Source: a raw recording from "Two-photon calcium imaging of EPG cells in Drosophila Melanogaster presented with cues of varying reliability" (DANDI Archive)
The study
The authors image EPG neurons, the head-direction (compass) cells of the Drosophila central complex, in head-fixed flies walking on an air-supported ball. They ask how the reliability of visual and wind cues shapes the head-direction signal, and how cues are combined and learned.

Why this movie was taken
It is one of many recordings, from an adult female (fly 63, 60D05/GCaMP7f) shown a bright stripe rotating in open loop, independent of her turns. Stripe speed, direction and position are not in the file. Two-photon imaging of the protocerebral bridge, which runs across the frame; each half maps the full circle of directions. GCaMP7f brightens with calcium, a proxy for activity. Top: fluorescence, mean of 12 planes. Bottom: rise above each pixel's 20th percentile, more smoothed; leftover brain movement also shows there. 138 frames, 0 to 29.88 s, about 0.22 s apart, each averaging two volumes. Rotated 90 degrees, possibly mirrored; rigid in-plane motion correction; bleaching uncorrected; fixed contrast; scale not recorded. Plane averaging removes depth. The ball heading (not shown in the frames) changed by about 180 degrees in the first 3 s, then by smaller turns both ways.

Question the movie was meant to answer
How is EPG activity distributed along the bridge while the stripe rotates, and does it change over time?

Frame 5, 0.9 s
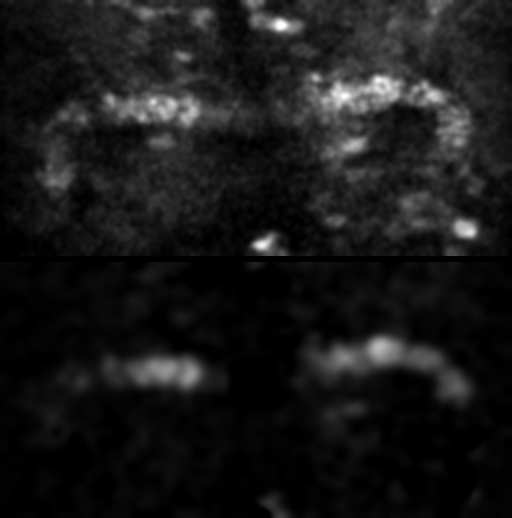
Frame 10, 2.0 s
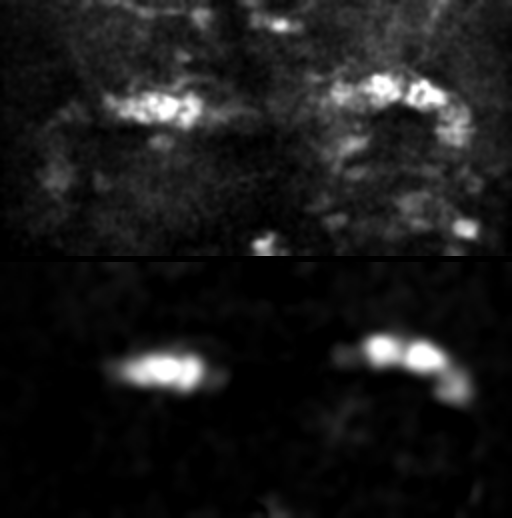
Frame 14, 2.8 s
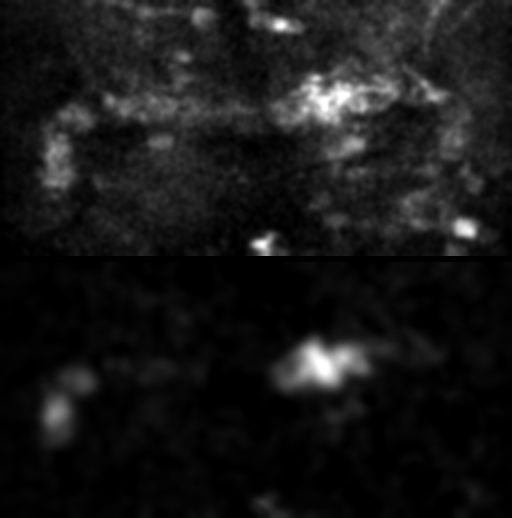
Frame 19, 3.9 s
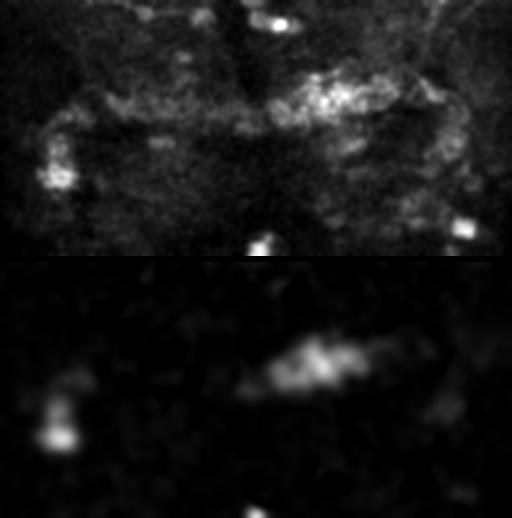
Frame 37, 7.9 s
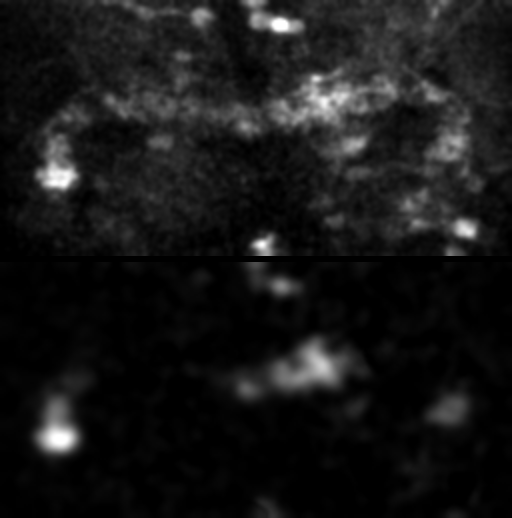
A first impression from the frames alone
The same handover takes different forms on different turns: backward spread, both ways at once, or clean wraparound. Seen: at 16.1 s (and less at 23.8 s) activity spreads backward from the old sites while the wraparound limb also glows, and the spread resembles 0.7 s, when the bump really slid backward. At 5.0 s the pattern resembles 0.9 s, with middle, bend and limb lit together. At 8.5 s nearly the whole bridge is dim and lit. At 20.3 and 28.1 s the limb wins and the middle follows, a cleaner forward wrap. Established: ring-attractor theory lets a bump slide or jump depending on input strength and distance. Inference: at this phase the network may be close to a choice between two routes, with small differences in self-motion or state tipping it; the first half-turn would be the extreme case. GCaMP7f decay, two-volume averaging and different sampling phases could make one process look variable.

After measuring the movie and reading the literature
Compass signal backs up before some leaps
As a stripe circles a fly, the brain's compass signal leaps to nearly the opposite direction once per turn at almost the same moment, but it first backs up by a different amount each time: by 30 degrees or more on two of seven turns in this fly and on four of eight in a second fly; the cause is not settled.

The compass bump follows the rotating stripe, about 92.5 degrees a second, but unevenly: twice per turn it dwells and then moves fast. The handover out of the left limb and midline zone falls 0.64 to 0.80 s into the stripe cycle on seven of seven turns. What differs is the form.

At 4.5 and 16.3 s, and less at 24 s, activity moves back along the bridge while the old peak fades and the forward end also lights. At 12.3, 20.3 and 27.9 s the forward end dominates. The backward flank varies from 0.26 to 0.64 of its range against noise near 0.05, the two halves agree (r=0.87), and backward and forward trade off (r=-0.96). The decoded direction reverses by 0 to 39 degrees before the leap, and by no more than 2 at the opposite handover. Resampling shows that frame timing cannot make this variation (SD 0.002 against 0.151), although events shorter than the two-volume average stay hidden. On four turns the backward zone needs nothing beyond a crossfade; on three it does. The forms are a continuum, and the first half-turn is a separate event during fast turning.

A second fly, with the bump travelling the other way, reversed by 0 to 77 degrees, by 34 or more on four of eight handovers. There, two of seven opposite handovers reversed too, and larger reversals came with slightly later leaps. A closed-loop wind recording shows no collapse, but fly and cue differ.

The reader guessed that self-motion tips the balance. That is untested in the proper sense: stripe position and full-rate heading are missing. In the second fly reversals follow turning (r=0.79, p=0.015, n=7), but they also grow with time, the heading-shift test ranks 3rd of 27, the time-controlled correlation has p=0.10, and direction cannot be separated from speed. In the main fly the relation is not reliable. So variable reversal is seen in two flies; a near tie between routes is inferred; self-motion as the cause is a lead.

The nearest paper opened, PMC7419142, models jump and slide after a 180-degree cue step, with a mixed regime. What is left is the graded reversal in living flies. The source paper's Extended Data Fig. 7 covers open-loop rotation and could not be seen. The next test is to regress reversal on full-rate turning, separating direction from speed, over all blocks at 60 to 120 degrees a second, with unaveraged volumes and recorded stripe position.

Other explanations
1. Sampling phase and two-volume averaging: below 0.05 as the source of the variation. Resampling each interpolated handover at all seven real frame phases gives an SD of 0.002 in the right backward flank against 0.151 observed, and 0.016 against 0.150 for its peak. Limit: templates come from already averaged frames, so events faster than about 0.2 s are untested.

2. Calcium decay or crossfade as a full account: about 0.1. On the strong turns the flank rises from 0.34 and 0.16 to about 0.85 before the leap. A two-template crossfade fits poorly (0.30-0.51) and leaves 0.28, 0.36 and 0.20 in the backward zone on turns 1, 4 and 6, but 0.10, 0.06, 0.07 and -0.05 on the other four, so those need no extra component there. Decay must broaden all handovers.

3. Drifting cue-to-bump offset or ongoing map learning: about 0.35, may coexist. Earlier position predicts poorly (main r 0.3-0.4; fly 64 about 0.1), but the time trend in fly 64 keeps it open.

4. Arousal or walking speed without direction: about 0.25; not separable in fly 64. In the main movie unsigned turning gives r=-0.32, p=0.54.

5. Stripe out of view behind the fly, leaving the bump to self-motion: about 0.35, compatible with the best explanation, untestable here.

6. Brain movement or bleaching: below 0.05, since distant matching sites in both halves change together. The mean of 12 planes could hide movement in depth.

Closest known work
Nearest opened: PMC7419142 (passages), fly and locust compass model. After a 180 deg cue step the modelled fly bump jumps and the locust bump slides, with a parameter band giving both across trials. Same: jump against slide at large cue distance. Left as new: the measured, turn-by-turn graded reversal before a leap in living flies under a continuously rotating cue, in 2 flies.

PMC5440168 (passages): self-motion moves the EPG bump, two matching bumps on the bridge, cue jumps can reset it. Differs: mostly darkness, no open-loop handovers in the passages seen.

PMC12321575 (source, passages): 120 deg cue shifts followed on some trials and not others. Differs: preference over minutes, not the path of each leap.

PMC5328262 (passages): landmark and motion model, nothing on route. PMC12724720: no matching passage. PMC6578512 (Zhang 1996) could not be opened, so it is a lead only.

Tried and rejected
Three separate classes: rejected. My earlier wording that the bias acts without altering when the leap happens: withdrawn, because in fly 64 larger reversals go with later crossing, up to 0.19 s (r=0.84, p=0.009, n=8), about one frame. My earlier count of the eighth fly 64 handover as a standing case: withdrawn for lack of heading data. Turning as predictor in the main movie: not reliable. Prior bump position: weak. Pooled p=0.0004: not used, as it leans on the first event. rec_15982055 as same-fly replicate: aliased. Frame differences in a check wrapped in 8-bit arithmetic and were redone in a check. Arc traces of the dim movies failed in a check and were redone in a check. Phase wraps such as 224 deg in one half were not used.

